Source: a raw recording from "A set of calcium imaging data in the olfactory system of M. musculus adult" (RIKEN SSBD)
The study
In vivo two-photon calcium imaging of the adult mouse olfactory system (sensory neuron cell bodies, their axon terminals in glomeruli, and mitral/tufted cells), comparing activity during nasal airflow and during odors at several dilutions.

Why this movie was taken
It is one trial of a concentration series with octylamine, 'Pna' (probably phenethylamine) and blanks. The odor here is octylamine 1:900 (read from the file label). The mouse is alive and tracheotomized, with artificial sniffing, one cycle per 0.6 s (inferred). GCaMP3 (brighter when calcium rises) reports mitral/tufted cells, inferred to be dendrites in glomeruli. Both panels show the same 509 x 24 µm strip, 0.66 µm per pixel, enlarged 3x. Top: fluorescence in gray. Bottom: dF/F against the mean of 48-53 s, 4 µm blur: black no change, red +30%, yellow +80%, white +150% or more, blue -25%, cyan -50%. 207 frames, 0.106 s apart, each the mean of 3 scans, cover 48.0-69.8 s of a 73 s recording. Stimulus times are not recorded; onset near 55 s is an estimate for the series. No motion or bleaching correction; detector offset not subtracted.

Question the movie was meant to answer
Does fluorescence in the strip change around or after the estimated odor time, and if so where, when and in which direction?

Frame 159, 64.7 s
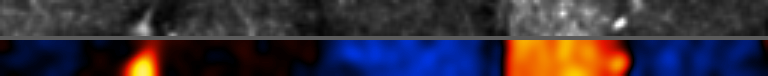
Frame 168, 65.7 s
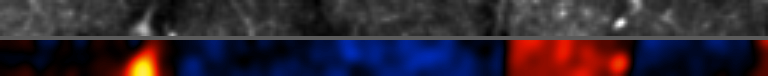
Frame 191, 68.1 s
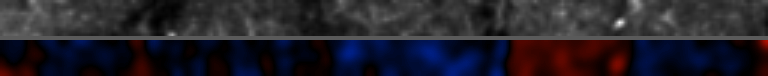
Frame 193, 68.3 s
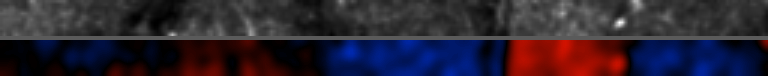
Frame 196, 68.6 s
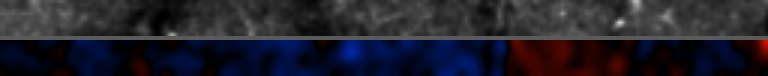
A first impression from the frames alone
Sniff pulses of the second glomerulus shift by about half a cycle after the far-end glomerulus switches off. Frames: from about 62.3 s the second glomerulus is high when the far-end dendrites are low (65.4, 66.0 and 68.3 s) and low when they are near baseline (65.7, 68.1 and 68.6 s). Before the odor the two cycled nearly together. The background does not predict one glomerulus changing sniff phase while its neighbour keeps its own. Inference: a lingering excitation may be cut by inhibition on each clean sniff, or residual odor may arrive later in the cycle. An after-response whose sniff phase is inverted could tell the bulb that the odor has gone.

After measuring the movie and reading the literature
Lingering smell signal pulses late in each sniff
In three of three trials where one relay station in a mouse's smell centre stayed active after a smell, it pulsed about a third of a sniff cycle (roughly 0.2 s) later than before the smell, for a reason these recordings cannot settle.

The tests that would give the cause (sensory axons in this glomerulus, varied odor duration, paused airflow, blocked inhibition) cannot be run on these files. What follows is a timing result from one glomerulus of one mouse.

Each artificial sniff makes the glomeruli brighten and dim, even without odor. The second glomerulus (G4) normally pulses nearly with its outer neighbour G5 (r = +0.66). Octylamine 1:900 excites both. G5 ends at 61.9 s; G4 and its border body decay until about 69 s, and G4 is now high when G5 is low (r = -0.86). The reader's observation is real. Against its own baseline G4 peaks 122 deg later, about 0.2 s, or a third of a cycle; the other glomeruli stay within 17 deg. Null windows scatter by 21 deg at the 95th percentile.

It occurs in 3 of 3 trials with a clear G4 after-response (+122, +120, +113 deg) and in 0 of 2 without (blank -22, 'Pna' 1:8100 -3). Antiphase with G5 is weaker in the other two (-0.57, -0.42).

Several results narrow the first account. In both octylamine trials G4 first advances during odor, by about 80-120 deg. In 'Pna' 1:900 a weak late phase is already present at 59-61 s, so offset is not a proven trigger. In octylamine 1:100 some neighbours also lose or change rhythm.

Lateral motion, saturation, fit bias, fit frequency and frame sampling do not produce the shift. At matched brightness, G4 is -25 deg early in odor and +113 deg after, which argues against a focus artefact; axial position itself was not measured.

Two causes remain nearly equal. Residual odor reaching the sensory neurons late in the cycle needs no rhythm from neighbours, and in octylamine 1:100 G4 pulses strongly (11.2) while G5 is silent (0.1). But the stronger dose leaves the smaller elevation. Persistent excitation cut by sniff-locked inhibition fits the antiphase relation and known respiration-linked inhibition, but the silent neighbours, and an amplitude that grows while the elevation falls, speak against its simple form. Ordinary latency shifts, about 3-24 ms, are too small.

The nearest opened paper, PMC7378796, reports phase advance during excitation. What is left as new is a large delay in the lingering response. Ten searches did not find it, but the probable source paper, Iwata et al. 2017, could not be read, so novelty is provisional.

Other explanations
1. Persistent excitation cut by sniff-locked inhibition (about 40%). For: G4 is low when G5 is high in 3 of 3 trials (r -0.86, -0.57, -0.42); respiration-linked inhibition gates mitral/tufted responses (PMC5179112); putative tufted cells hyperpolarize after inhalation (PMC7378796). Against: in Oca100 the imaged neighbours are nearly silent (G5 amplitude 0.1 at 62.9 s; only G1 pulses, 1.4) when G4's late pulses are largest, and as G5 recovers to 3.7 G4's pulses fall to 7.7; in Oca900 G4's amplitude rises 8.2 to 12.3 while its elevation falls 63 to 44, unlike dips proportional to a plateau; rise/fall shape shows no abrupt dips (0.42-0.51 vs 0.44-0.47 of cycle). Unimaged inhibitory sources remain possible.
2. Ordinary latency increase from falling concentration or adaptation (about 8%): reported medians are about 3-24 ms (PMC4672005), here about 200 ms.
3. Focus, motion or brightness artefact (under 3%): lateral sniff movement 0.03 um or less. In Oca900 the same pixels at matched brightness are -25 deg early in odor (mean 89.7) and +113 after (93.5). Axial movement was not measured directly.
4. Saturation (under 2%): 0.0001 of G4 pixels near ceiling after odor.
5. Frequency drift: within trial mostly -5 to -25 deg; referenced to G1 the shift is +125 to +138 deg for fit frequencies 1.655-1.68 Hz in the three trials, and -15 to +9 in the two without.
6. Averaging or excerpting (under 1%): 0.106 s samples give 5.6 per cycle and all ROIs share them; half the frames alone give +105 to +127 deg. The excerpt ends at 69.8 s, so recovery in Oca900 and Oca100 is not seen.
7. Light from G5 (under 1%): smaller than G4's pulses and opposite in phase; in Oca100 G5's amplitude is 0.1 at 62.9 s.

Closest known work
Nearest opened: PMC7378796: putative mitral cells fire earlier during excitatory odor (207 vs 269 ms after inhalation), graded with rate. Same: odor moves sniff phase, matching G4's advance during octylamine. Left as new: a roughly 0.2 s DELAY confined to the slow response and after-period of one glomerulus.
PMC4672005 (passages): lower concentration or adaptation delays M/T responses by about 3-24 ms. Same direction, about tenfold smaller, during odor.
PMC5179112 (passages): respiration-linked inhibition gates sensory-evoked activity to other phases; optogenetic input, no odor after-response.
PMC8059884 (passages): some glomerular glutamate responses return slowly to baseline after odor; sniff phase not seen in those passages.
PMC3578271 (passages): OFF responses in 3% of responding juxtaglomerular cells, 2% of glomerular regions; not sniff-resolved.
PMC6397952 (passages): M/T cells signal concentration decrease by spike count per sniff.
PMC6597857 (passages): artificial-inhalation timing by cell type. PMC3610170 (passages): sniff-locked M/T calcium. PMC8578712 (passages): sensory input sets most inhalation-linked timing. None showed a post-odor phase inversion in the passages read.
Recalled only, not opened: Patterson et al. 2013 on an odor afterimage (searched); Fukunaga et al. 2012 (cited).

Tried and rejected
Repeated frames: none in five movies. Motion 0.03 um or less and saturation 0.0001: rejected as causes. Slow response biasing the fit: rejected, adding or multiplying it into the blank gives -22/-21 deg. Fit frequency and half-frame sampling: no effect. 'Shift only after G5 switches off': not supported as worded. 'Amplitude minimum at the switch': only in Oca900; in Oca100 the minimum (4.2) is at 57.8 s, well before the switch (6.7 at 61.4 s), so it is not used as evidence. 'Neighbours keep phase': true in Oca900 and Pna900; in Oca100 G2 is -106 deg at amplitude 0.4, G5 is -34 and reaches -104 at 67.4 s, and G1 advanced during odor. Pulse shape: uninformative. Bright cell at x 138-150 as control: modulation too weak. Not runnable: full-rate scans, odor duration, airflow pause, sensory axons, axial position.

